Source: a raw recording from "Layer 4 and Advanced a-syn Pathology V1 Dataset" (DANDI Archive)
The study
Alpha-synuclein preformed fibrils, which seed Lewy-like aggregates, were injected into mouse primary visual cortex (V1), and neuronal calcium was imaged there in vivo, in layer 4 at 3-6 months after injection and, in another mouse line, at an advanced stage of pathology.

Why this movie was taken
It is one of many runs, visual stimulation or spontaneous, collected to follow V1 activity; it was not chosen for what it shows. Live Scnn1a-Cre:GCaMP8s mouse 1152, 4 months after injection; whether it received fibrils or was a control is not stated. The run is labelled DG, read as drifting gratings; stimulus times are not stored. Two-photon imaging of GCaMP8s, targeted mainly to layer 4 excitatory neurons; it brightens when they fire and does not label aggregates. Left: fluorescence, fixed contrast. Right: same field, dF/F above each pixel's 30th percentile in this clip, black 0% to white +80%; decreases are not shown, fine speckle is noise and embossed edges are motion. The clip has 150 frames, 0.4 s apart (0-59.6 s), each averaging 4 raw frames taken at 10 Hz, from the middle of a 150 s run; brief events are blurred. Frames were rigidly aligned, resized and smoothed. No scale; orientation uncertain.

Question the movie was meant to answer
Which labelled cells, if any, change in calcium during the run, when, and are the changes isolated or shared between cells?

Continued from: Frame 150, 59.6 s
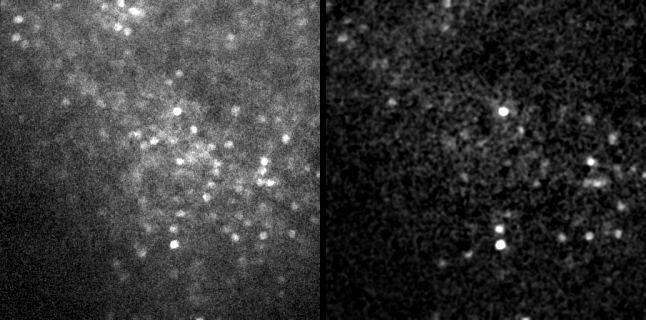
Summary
Layer 4 neurons of V1 generally receive thalamic visual input and excite one another. Firing admits calcium, GCaMP8s brightens, and the signal fades as calcium is cleared. Two things happen here. Somatic activity kept passing between small sets of cells: a neuron below the cluster fired to about 5.6 s; others followed singly or in small groups, including two flanking cells that rose together near 12.4, 15-16 and 20 s, an abrupt central event at 21.6 s and an upper group near 28 s. One flank responded at 40-42 s, about seven scattered cells started together at 43.2 s, and from about 48 s the opposite flank, beside the very bright soma, was active and only partly tapered by 59.6 s. The neuron active at the start rejoined at 50.8 s. Meanwhile the diffuse signal rose and fell across the field about every 4 s.

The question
The movie answers this largely. Many labelled cells change, and the compact ones are convincing when they rise or persist against the diffuse signal: the central neuron at 21.6 s, the upper soma at 27.6-29.2 s, the soma below the cluster from 41.2 s, and the cells below the cluster and at its top by 59.6 s. Most somatic changes are isolated or staggered; some are shared within small groups (14.4-16, 37.2, 40-42, 43.2 and 50-58 s). No convincing burst of the whole soma population appears. The change that is shared is the diffuse one, with a period close to 4.0 s. All four grating-labelled runs examined carry this rhythm and two spontaneous runs, one from this mouse, do not, so it is probably visually driven. Cell onsets favour its rising half only modestly. Tuning and pathology cannot be judged without stimulus identities and treatment.

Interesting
1. The diffuse signal follows a 4 s rhythm. Neuropil driven by each grating is the likely source; in layer 2/3 it is more reliable than single somata (PMC5519560). Quiet somata change less than a brightness flicker would make them, and tissue barely moves sideways; a small periodic focus shift is not excluded. I am sure of the rhythm, fairly sure of the cause. Test with stimulus times and a calcium-independent reference channel.

2. Many somata stay raised far longer than one 4 s cycle: one below the cluster from 41.2 to 59.6 s, while its neighbour fired to 5.6 s and again from 50.8 s. The soma pattern turns over equally slowly in this mouse's spontaneous run, so grating tuning alone is a poor explanation. Ongoing network state, altered excitability, slow calcium clearance or slow focus drift could contribute. I am sure of the persistence, unsure of the cause. Test with full-run traces, targeted electrical recording, depth tracking and fibril-control comparisons.

3. Opposite flanks had separate phases (40-42 s; from about 48 s), yet over the clip close cells were no more correlated than distant ones. In mouse V1, similar tuning is only weakly clustered (PMC4974656), so these groupings may be occasional. I am moderately sure of the two phases, unsure of the cause. Test by aligning trials to gratings and comparing with shuffled cell positions.

